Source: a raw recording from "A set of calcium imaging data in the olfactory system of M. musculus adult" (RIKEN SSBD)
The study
In vivo two-photon GCaMP imaging of the adult mouse olfactory system, at sensory neuron cell bodies, their axon terminals in olfactory bulb glomeruli, and mitral/tufted cells. The collection compares activity during nasal airflow (natural breathing, artificial sniffing or continuous flow) and during odors at several dilutions.

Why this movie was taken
It is one of repeated trials at airflow rates 100, 200 and 300 in field anterior1; this is rate 200 (probably mL/min), trial 2. GCaMP (variant not recorded) reports calcium in olfactory sensory neuron axon terminals in glomeruli. Both panels show the same 509 x 509 µm field, 1.99 µm per pixel. Left: fluorescence in gray, fixed contrast, lightly smoothed. Right: dF/F against the mean of 0-9 s, blurred by 4 µm; black no change, red +12%, yellow +32%, white +60% or more, blue -10%, cyan -20%. There are 104 frames, 0.429 s apart, 0.0 to 44.2 s, as a 3-frame running mean. Stimulus times are not recorded; an onset near 13 s is only inferred from other trials, and no offset is given. No breathing trace, motion or bleaching correction. Sniffs cannot be resolved; fast flicker or banding may be aliasing.

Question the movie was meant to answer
Does calcium in these axon terminals change during nasal airflow and, if so, when and in which glomeruli?

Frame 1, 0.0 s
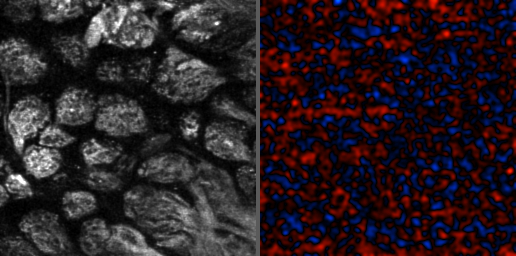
The olfactory sensory neuron terminals are at rest, with no glomerulus standing out from its own baseline. GCaMP fills the axons of these neurons, whose cell bodies lie in the nasal epithelium. Their terminals form the rounded, mottled glomeruli, while streaming bundles at the lower right are probably axon fascicles of the nerve layer running in to their targets. The dark gaps between glomeruli probably hold juxtaglomerular cells and other tissue lacking the sensor.

From other work, axons expressing the same odorant receptor converge on the same few glomeruli, so each glomerulus reports roughly one receptor's input. Spikes arriving there open presynaptic calcium channels, and the calcium drives glutamate release onto mitral/tufted and periglomerular cells; GABA and dopamine feedback can restrain that entry. Many sensory neurons also respond to air pressure, apparently through the odor transduction cascade, so airflow alone may excite some receptor types, although trace odorants in the air could do the same.

Resting brightness differs between glomeruli, which may reflect axon density, GCaMP expression or resting calcium and does not rank activity. The dF/F changes are small, mixed in sign and ignore glomerular borders; the faint horizontal bands may be aliased breathing or scan noise. Airflow will test which glomeruli break from this baseline.

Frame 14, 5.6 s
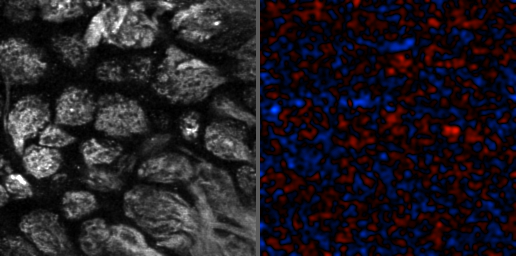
The sensory neuron terminals stay at rest, and no glomerulus has entered a sustained calcium response. Patches of dF/F remain small, change sign between moments and cross glomerular borders. Axons sharing a receptor should instead raise calcium across much of their common glomerulus. Spontaneous spiking probably continues in these axons, but without enough synchrony to lift a whole glomerulus above the noise. Baseline inhibition of their terminals is also possible, but cannot be judged here.

The one candidate is the small, bright glomerulus right of centre: its lower part is slightly below baseline early in the interval and slightly above it at 4.7-5.6 s. This could be a brief burst in a few axons, but a slight tissue shift would do the same in so compact and contrasty a structure. A thin dip along the lower edge of the large upper glomerulus also suggests movement, so I would not count either as activity yet.

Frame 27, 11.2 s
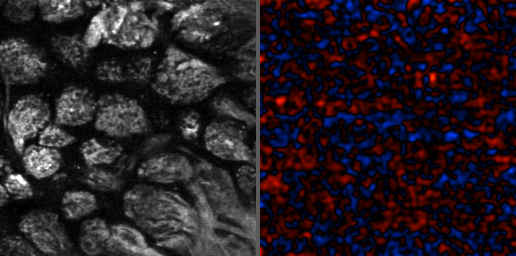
The sensory neuron terminals remain at rest as far as this signal can tell, and no glomerulus has begun its own calcium response. Fluorescence dips weakly across many glomeruli at 6.4-7.3 s, then sits slightly above baseline in places from 8.6 s. These shifts run in bands through neighbouring glomeruli and the gaps between them, whereas a receptor-specific input should respect the border of its glomerulus. Breathing-locked firing shared by many axons could contribute, but slight tissue or focus movement, or scan noise, explains the bands more simply.

The small bright glomerulus keeps the rise in its lower part until about 6.0 s and returns to baseline by 6.9 s. So short and partial a rise, lasting about 2 s in all, could be a burst in a few axons but is not a lasting response. A new spot at the upper edge of the tall left-hand glomerulus lasts from about 8.6 to 11.2 s, longer than most flicker. A few axons may be firing there, but the rest of the glomerulus does not join in and an edge is sensitive to displacement, so I would not call it recruitment.

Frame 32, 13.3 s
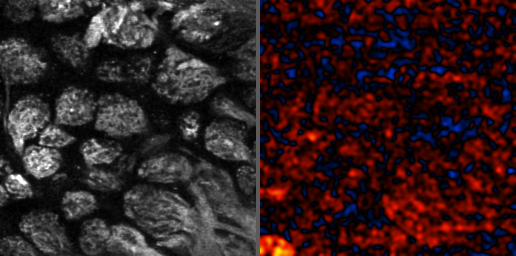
Sensory neuron terminals in one glomerulus have begun a clear calcium response, the first in this trial. The dim glomerulus cut off by the lower-left corner is near baseline at 12.9 s, then rises to roughly 10-25% over most of its visible area at 13.3 s. Many axons of one receptor type are probably firing together and opening presynaptic calcium channels. Its low resting fluorescence did not predict this. A dim baseline helps a fractional change look large, but the absolute increase here is also the biggest among the measured glomeruli, so the strong drive is real.

The large striated glomerulus toward the lower right rises more weakly, by about 5%, filling much of its outline, so it is probably being recruited too. Small spots near the left edge and in the small left-hand glomerulus are only candidates. A faint rise also crosses gaps, so movement or out-of-focus axon signal may contribute.

The timing fits the inferred airflow onset, but the averaging blurs it by about one frame, and pressure cannot be told from trace odorants. The small lower-left glomerulus that brightened at 12.0-12.4 s has already faded.

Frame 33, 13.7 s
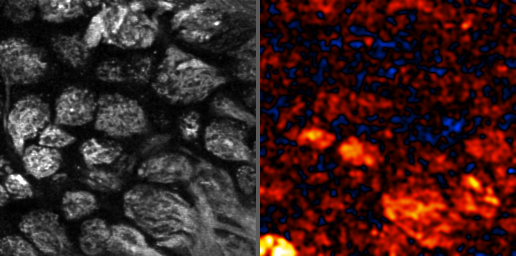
Airflow, if it began near 13 s as inferred, is now recruiting a distinct subset of sensory neuron inputs. The terminals in the lower-left corner glomerulus climb to about 35% in most of their area and near 60% in the brightest parts. The large striated glomerulus reaches roughly 10-20% through much of its outline, confirming its recruitment. The small left-hand glomerulus and the streaky one just to its right, near the centre, join at similar strength, and the large right-hand glomerulus rises weakly.

Close neighbours, including the round glomerulus below the small left-hand one, stay near baseline. Such border-respecting contrast argues for receptor-specific spiking and presynaptic calcium entry, rather than whole-field movement. The frame averaging can turn a nearly simultaneous onset into this ramp, so I would not rank latencies.

Elongated patches also rise among the probable axon fascicles at lower right, perhaps from calcium in firing axons or from an active glomerulus partly beneath them. The left-edge candidate weakens. The small bright glomerulus right of centre lies slightly below baseline, too little to call suppression.

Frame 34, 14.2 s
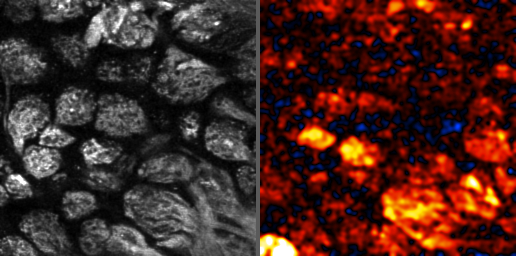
The recruited sensory neuron inputs are now strengthening: calcium climbs in glomeruli that had already responded, and more show themselves. The lower-left corner glomerulus is at or near the top of the scale. The small left-hand glomerulus and its streaky neighbour reach about 20-35%, the striated one 15-30%, and the large right-hand glomerulus fills its outline at roughly 10-15%, confirming its recruitment. Two small structures at the upper edge of the field also reach about 20%, so they are probably glomeruli driven by the same airflow. Continued spiking probably adds presynaptic calcium faster than it is cleared, though GCaMP's lag and the frame averaging also stretch the rise.

The large lower-left glomerulus beside the corner one and the curved glomerulus near the lower edge rise weakly too, by about 6-10%; weak firing or out-of-focus axon light could do this. The elongated patches among the probable fascicles strengthen in place, one approaching 60%. Their fixed, streaky shape suggests active axon bundles, but parts of a glomerulus beneath remain possible.

Many other glomeruli stay near baseline, so the drive is still selective. The small bright glomerulus right of centre remains slightly low. Reduced firing or feedback inhibition could cause this, but so could slight movement, and the two averages share data.

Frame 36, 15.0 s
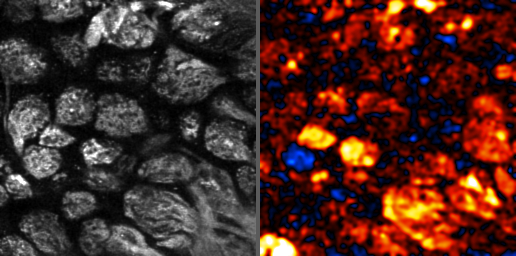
Airflow now appears to be pushing sensory inputs in both directions. The terminals in the round glomerulus below the small left-hand one, near baseline at 14.2 s, start to fall at 14.6 s and are about 7% low by 15.0 s over most of the glomerulus, sparing its lower border. Its active neighbour stays high, and the drop follows the glomerulus's sides and top without a paired bright rim, so movement is a weaker explanation. Resting spiking in these axons may have fallen, perhaps because airflow removed or opposed a background stimulus; GABA or dopamine feedback could also restrain presynaptic calcium entry. GCaMP cannot separate these causes.

Most earlier responders peak at about 14.6 s and then level off, suggesting that calcium entry and clearance are approaching balance; the corner glomerulus stays near the top of the scale. The two structures at the upper edge climb to about 40% on average, among the strongest responses in the field, and the right part of the large upper glomerulus and a tiny glomerulus below the suppressed one also rise. The brief rise in the large lower-left glomerulus passes its peak. The small bright glomerulus right of centre returns toward baseline, weakening its case for suppression.

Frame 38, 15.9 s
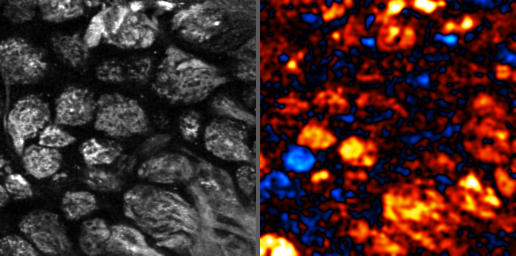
Airflow is still reducing calcium in some sensory terminals, and the decrease now reaches a second glomerulus. The round glomerulus below the small left-hand one deepens to roughly -12% over all but its lower border, so the drop is sustained, not flicker. The small bright glomerulus near the left edge, down and left of it, starts to dip at 15.4 s and averages about -5% by 15.9 s. Small patches within the two large upper glomeruli also fall, by about 7-14%. Gradual deepening would suit GCaMP unbinding calcium as tonic spiking falls, with ongoing presynaptic feedback as the alternative. The tiny glomerulus just below the round one stays raised, so a local focus shift or spreading inhibition that affects all neighbours equally fits poorly.

The earlier responders ease together from their 14.6 s peak: the small left-hand glomerulus, its streaky neighbour and the large right-hand one by about a quarter, the corner and striated ones somewhat less. Adaptation in the nasal cilia or feedback on release sites could cause this. The two upper-edge structures instead hold near 45%. The large lower-left glomerulus is back near baseline; a weak dip scattered over it is not convincing.

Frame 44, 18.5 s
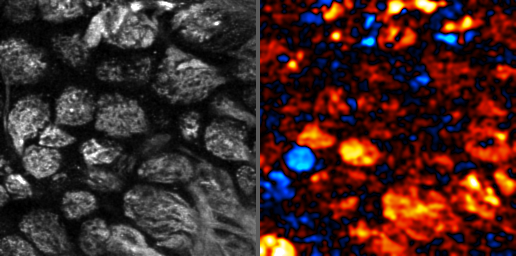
Airflow now holds the sensory inputs in a sustained pattern of opposing responses. Calcium in the terminals of the round glomerulus falls a little further, from about -14% toward -17%, and its small neighbour near the left edge stays low, near -7%. A dip lasting over 3 s with little further drop suggests a lowered steady state, whether from reduced tonic spiking or ongoing presynaptic inhibition.

Among the excited inputs, the early decline has given way to a plateau: the small left-hand, streaky, striated and large right-hand glomeruli largely hold, so their axons probably keep firing. The corner glomerulus slips slightly, though part of it remains at the top of the scale. The tiny glomerulus below the suppressed one loses about half its rise, unlike the others, so its axons may be firing less or it may be sensitive to movement.

Along the upper edge, two small structures stay about 45% up, while patches inside the two large upper glomeruli sit about 15% down. Rises and dips lie side by side, but a lateral tissue shift explains almost none of the pattern. These crowded outlines may therefore hold axons of several receptor types, some excited and some suppressed by airflow, though a change of focus cannot be excluded.

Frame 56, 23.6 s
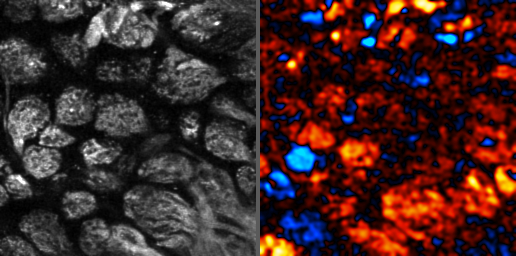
Airflow still appears to drive the opposing sensory inputs, but at the end of this interval the excitation is fading. The round glomerulus holds near -20%, at the bottom of the scale, and its small left-edge neighbour stays low, so neither has recovered. The large lower-left glomerulus shows only a patchy dip of 2-3% from 19.3 s, then falls more coherently to about -3 to -5% at 23.2-23.6 s, with parts near -10%. Tonic spiking in these axons may be reduced, or presynaptic feedback building, with excited axons out of focus hiding part of the dip until they quieten.

Among the excited inputs, the streaky glomerulus eases gradually, while the striated, small left-hand and corner ones hold a plateau below their early peak. The corner glomerulus stays near 40% until about 22.7 s, then slips to roughly 30% by 23.6 s, and the others weaken as well. Slow adaptation could explain the gradual losses; the late shared drop might mark falling airflow drive, but one frame cannot establish an offset. The tiny glomerulus below the suppressed one wavers between about 10% and 25% on a roughly 4 s cycle, which could be slow modulation of firing or aliased breathing. The right-edge glomerulus climbs slowly to about 20%, against uniform bleaching, and the upper-edge structures hold near 40-45% until about 23 s.

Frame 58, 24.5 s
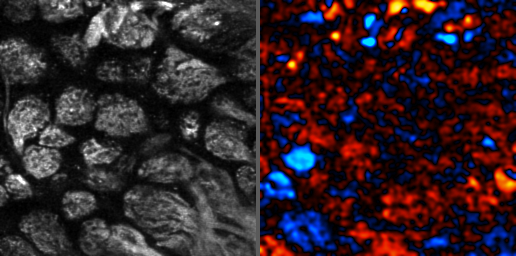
The excited sensory inputs are now switching off together, which supports the earlier suspicion that airflow drive ended, probably near 23 s. Between 23.6 and 24.5 s, the striated and streaky glomeruli fall from roughly 12-17% to about 5%, the small left-hand one to about 6%, the large right-hand one reaches baseline, and the corner glomerulus drops from near 30% to about 10%. Such a joint fall after a long plateau fits spiking stopping across several receptor types while terminals clear calcium and GCaMP releases it; the averaging blurs the true speed.

The reduced inputs do not rebound: the round glomerulus stays near -18%, and the left-edge and large lower-left ones dip further, to about -10% and -6%. These two deepen just as the excited inputs fall silent. Excitation, or light from excited axons out of focus, may have partly masked their dips during airflow; fresh inhibition at the offset is the alternative. Tonic firing may recover slowly, or presynaptic feedback may outlast the drive.

The two upper-edge structures fall more slowly, to about 25-30%, so calcium may clear more slowly in their terminals or their axons keep firing a little longer. The low patches in the upper glomeruli do not change. The right-edge glomerulus loses about a third of its rise, so part of it followed the drive.

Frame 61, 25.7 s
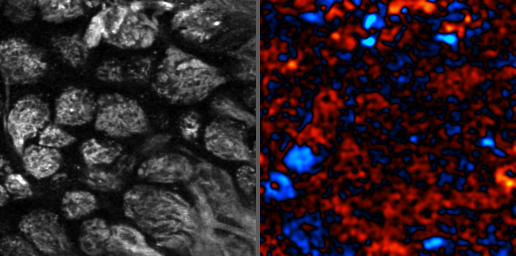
The sensory inputs are relaxing from both sides, as expected if airflow drive ended near 23 s. Calcium in the suppressed round glomerulus starts to recover, from about -18% at 24.5 s to near -14% at 25.7 s, over the whole dipped area. Its left-edge neighbour eases similarly, and the dip in the large lower-left glomerulus becomes weaker and patchier. Bleaching cannot reverse like this, so it is now a poor explanation for these dips. Tonic spiking is probably returning, or presynaptic feedback is lifting; a reversing focus drift would have to affect these glomeruli selectively.

Among the excited inputs, the corner glomerulus falls close to baseline, while the striated and streaky ones keep only a faint residue of about 3-5%. Their terminals are probably finishing calcium clearance, with GCaMP unbinding adding a lag. Recovery from suppression begins later than the main fall in excitation, so the two need not share a mechanism.

The two upper-edge structures lose about half of what remained, a decay tied to the end of the drive that supports real, slower-clearing responses. The low patches beside them stay about 15% down. The two signs therefore part company, which a single displacement would not produce. The right-edge glomerulus keeps a rise of about 12%, from lingering calcium or slow drift.

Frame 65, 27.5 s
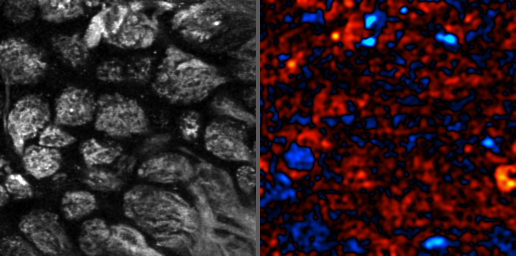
The suppressed sensory terminals continue toward rest, while the airflow-excited ones have mostly finished their response. Calcium in the round glomerulus rises steadily over the dipped area, from about -13% to nearer -7%, and its left-edge neighbour weakens into a patchier dip. The gradual return, over several seconds after the probable end of airflow, suggests slowly resuming tonic spiking or presynaptic feedback wearing off; GCaMP binding alone should be faster. The large lower-left glomerulus is only about 2-4% low by the end of the interval.

The corner glomerulus stays near baseline, and the large right-hand one fades into the background bands. The remaining rises in the striated and streaky glomeruli are too close to flicker to show continued firing. The two upper-edge structures also finish, falling to about 5%, some 4 s after the probable offset, while the low patches in the upper glomeruli stay about 15% down. Suppression there outlasts excitation, as it does in the round glomerulus.

The right-edge glomerulus instead brightens again, to about 17% on average and above 20% along its rim. Late activity or a slow change of focus could do this, and the movie cannot separate them.

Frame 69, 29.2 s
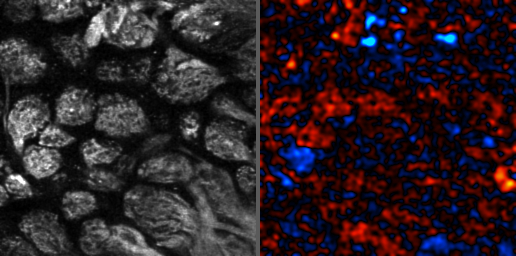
The sensory terminals are still settling, with glomeruli returning to rest at different rates. The dip in the large lower-left glomerulus breaks up into small patches by 29.2 s, so its calcium is nearly recovered. The left-edge neighbour loses most of the dip across its body and keeps only a thin strip along its upper border, which looks more like displacement than continued inhibition. Calcium in the round glomerulus stays near -8% with little further gain, so its return is less steady than I suggested. The low patches in the two upper glomeruli have not begun to recover and stay about 15% down. Slow restoration of tonic spiking or lingering presynaptic feedback could hold these inputs low.

The striated and streaky glomeruli fade further into the flicker, consistent with their axons having stopped airflow-driven firing. The small left-hand glomerulus keeps a weak rise of roughly 6-9%, little changed since the drive ended, that now fills more of its outline. Residual firing is possible, but similar rises run through the row above it, so a shared band or shift is as likely.

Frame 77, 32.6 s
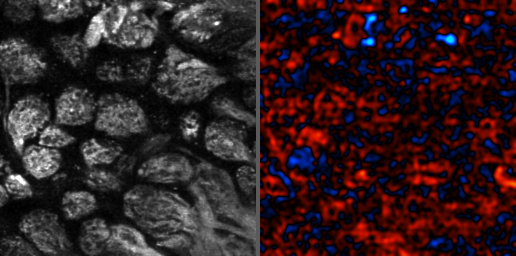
Most sensory terminals have returned close to rest, but some suppressed inputs have not fully recovered. Calcium in the round glomerulus creeps up from about -8% to -5%, while the large lower-left glomerulus keeps no coherent dip. The low patches inside the two upper glomeruli recover even more slowly, from about -15% to between -10 and -14%. Tonic spiking in these axons may be returning slowly, or presynaptic feedback may linger; a small residual focus shift could account for part of such stable dips.

The small left-hand glomerulus keeps its weak rise, roughly 5-10%, while the bands in the row above shift and fade. That makes a shared band less likely than I suggested at 29.2 s and leaves slight residual or renewed firing possible, but the rise sometimes hugs the upper edge, so displacement remains open.

A speck in the dim glomerulus below the streaky one does not fill its outline, and the stripes over the oval glomerulus to the right look like banding. I see no new recruitment.

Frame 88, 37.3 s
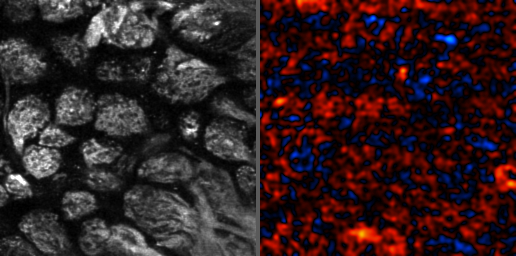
The suppressed sensory inputs are now moving back to rest. The terminals of the round glomerulus stay near -5% until about 33.5 s, then the dip thins into patches and by 37.3 s, at about -2%, is within the noise. In the large upper glomerulus the low patches also return, from about -8% to within 5% of baseline by 36-37 s, while the one in its right-hand neighbour recovers more slowly, from about -15% to -10%. Tonic spiking is probably being restored at different rates, or presynaptic feedback wearing off, some 14 s after the probable end of airflow.

The small left-hand glomerulus stays roughly 8% up, filling its outline at 35.2-35.6 s, then fades by 37.3 s. A brief bout of weak firing is possible, but the glomeruli in the row above also rise at 33.5-34.3 s, so a shared fluctuation is again plausible, more than I allowed at 32.6 s.

Near the lower edge, the bright curved glomerulus and its junction with its left neighbour brighten gradually, reaching about 25% in spots. Some axons may be firing spontaneously, but the patchy rise crosses their border, so slow tissue or focus drift fits at least as well. The right-edge signal persists too.

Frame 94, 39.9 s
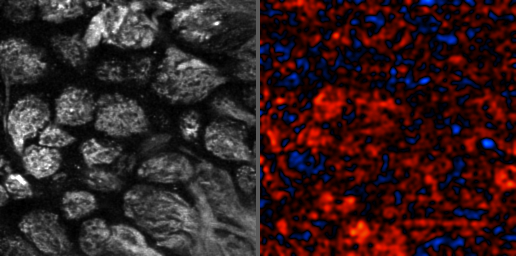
The round suppressed glomerulus has not quite settled at rest. From 37.8 s its dip fills in again, reaching only about -6 to -7% at 38.2-38.6 s, then fades to about -2% by 39.5 s. Tonic spiking in these axons may be fluctuating as it returns, or presynaptic feedback may still vary, but a change this small and brief is near the noise. A fresh airflow effect is unlikely, because no airflow-excited glomerulus rejoins in a sustained way. A thin raised crescent borders the dip's lower side; that border strip was spared by the earlier dip too, so its axons probably belong to another receptor type or lie at another depth.

The low patch in the right-hand upper glomerulus recovers from about -10% to -5%, the last clear part of the suppression to lift. At 39.5-39.9 s the small left-hand glomerulus and the round one above it rise together, by about 6-7%, as the dip thins. That again fits a shared fluctuation better than renewed receptor-specific firing. Two spots on opposite sides of the small lower-left glomerulus do not fill it, and the lower-edge and right-edge patches persist, from slow drift or weak firing.

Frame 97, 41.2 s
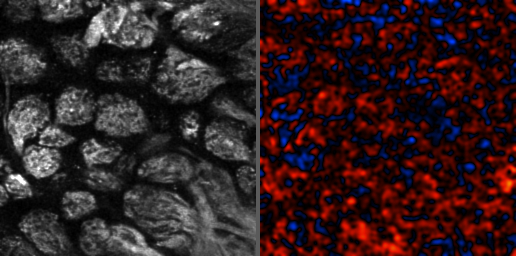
The sensory terminals remain near rest, and the round suppressed glomerulus now differs little from baseline. Its dip is about -3 to -4% at 40.3 s and lies mainly in the upper half by 40.8-41.2 s, while the raised strip along the lower border persists. A small remaining calcium deficit is possible, from incompletely restored tonic spiking, but a slight displacement or noise would be enough to produce it. The low patch in the right-hand upper glomerulus is likewise within about 4% of baseline, so airflow-linked suppression has nearly ended everywhere.

The rise shared by the small left-hand glomerulus and the round one above it weakens in both by 41.2 s, supporting a common fluctuation over receptor-specific firing. Weak dips appear in the tall left-hand glomerulus and around the small bright one right of centre, but they are patchy and the latter spreads into the gap, so I would not call new suppression. The lower-edge and right-edge patches persist, and no airflow-excited input rejoins.

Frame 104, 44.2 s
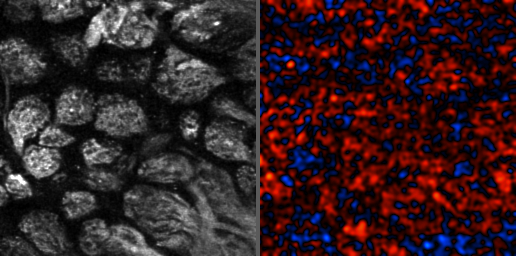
The sensory terminals end the trial near rest. The round suppressed glomerulus is still about 3-4% low on average, with its deepest parts larger; the dip narrows to a strip across the upper half at 42.1 s, fills more of the outline at 42.9-43.8 s, then shrinks slightly by 44.2 s. A small calcium deficit, from incompletely restored tonic spiking or lingering presynaptic feedback, remains plausible, but it is hardly larger than the resting fluctuation. The low patches in the two upper glomeruli have returned to baseline.

The shared rise in the small left-hand glomerulus and the round one above it breaks up, supporting a passing fluctuation. The large right-hand glomerulus dips patchily at 42.1-43.3 s, but the dip spills into the gap and fades. No airflow-excited input rejoins.

Overall, calcium rose in a subset of glomeruli from about 13 s and fell sharply near 23-24 s, while the round glomerulus and a few other inputs dipped later and recovered over 10-20 s. That timing fits airflow, but one trial cannot separate pressure from trace odorants.

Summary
Olfactory sensory neurons send axons into glomeruli, where spikes open presynaptic calcium channels and drive transmitter release. From other work, axons in one glomerulus share a receptor, and airflow alone excites the axons of about half of all glomeruli (PMC13116878). Here the terminals stayed near rest until about 13 s. At 13.3 s calcium rose clearly in the lower-left corner glomerulus and weakly in the striated one. By 14.2 s the small left-hand, streaky and large right-hand glomeruli and two small structures at the upper edge had joined, with a weaker rise in the curved glomerulus.

Calcium then fell in others: the round glomerulus from 14.6 s (sparing its lower border), patches inside the two large upper glomeruli from about 15 s, and the round one's left-edge neighbour from 15.4 s. The large lower-left glomerulus rose briefly, then dipped weakly. Excited inputs peaked near 14.6 s, eased to a plateau, and fell together at 23.2-24.5 s, as if the drive had stopped; the upper-edge structures took about 2-3 s longer. Suppressed inputs recovered later: the round glomerulus was about 8% low at 29 s, 5% low at 32.6 s and near baseline from 35 s, and the upper patches recovered between about 30 and 41 s. Lower tonic spiking or presynaptic feedback could explain the suppression.

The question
Yes, calcium changes, selectively and in both directions. Frames at 13.3-14.6 s show the rises, typically 10-30% in most responders and 50-60% in the corner glomerulus, while many neighbours stay near baseline. Frames at 15.0-23.6 s show sustained dips, near -20% in the round glomerulus (the bottom of the scale) and about 5-15% elsewhere. Detector offset was not subtracted, so true fractional changes are probably larger. Frames at 24.5-25.7 s show excitation ending and dips starting to reverse.

Four other trials of this field (two at rate 200, one each at 100 and 300) show the same main responders, the dip in the round glomerulus, and the same onset and 10 s duration. That makes chance or drift unlikely. Linking the changes to airflow still rests on inferred times, and nothing here separates pressure from trace odorants. The upper-edge pattern recurs in these trials and is not explained by lateral displacement, though a change of focus cannot be excluded.

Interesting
1. Suppression starts after excitation and outlasts it. From other work, many sensory neurons fire at rest (PMC13116878), so airflow could lower tonic firing in particular receptor types. Presynaptic inhibition is the alternative; GABA-B inhibition of these terminals is reported to be largely intraglomerular (PMC7335155), which makes spread from excited neighbours less likely. I am confident of the dip in the round glomerulus, moderately so of the left-edge one and the upper patches, and less so of the large lower-left one; the mechanism is a guess. Blocking GABA-B and D2 receptors in the bulb while imaging axon terminals and cell bodies would separate these.

2. Excited inputs lose roughly a quarter to two fifths of their peak within about 3 s, then mostly hold until the shared fall; the curved glomerulus hardly declines. In the one rate-100 trial checked the response faded almost completely while its timing suggests flow continued, and in the rate-300 trial it was larger. Adaptation may therefore depend on flow rate. Confidence is moderate, with one trial at each of these rates. Longer flow steps in filtered air, repeated at each rate, would test it.

3. Elongated patches among the probable axon fascicles rise with the glomeruli (14.2 s) and do so in the other trials, perhaps reflecting calcium in firing axons before they reach their targets. Confidence in that reading is low, since a glomerulus may lie beneath. Imaging at several depths and tracing the bundles would test it.

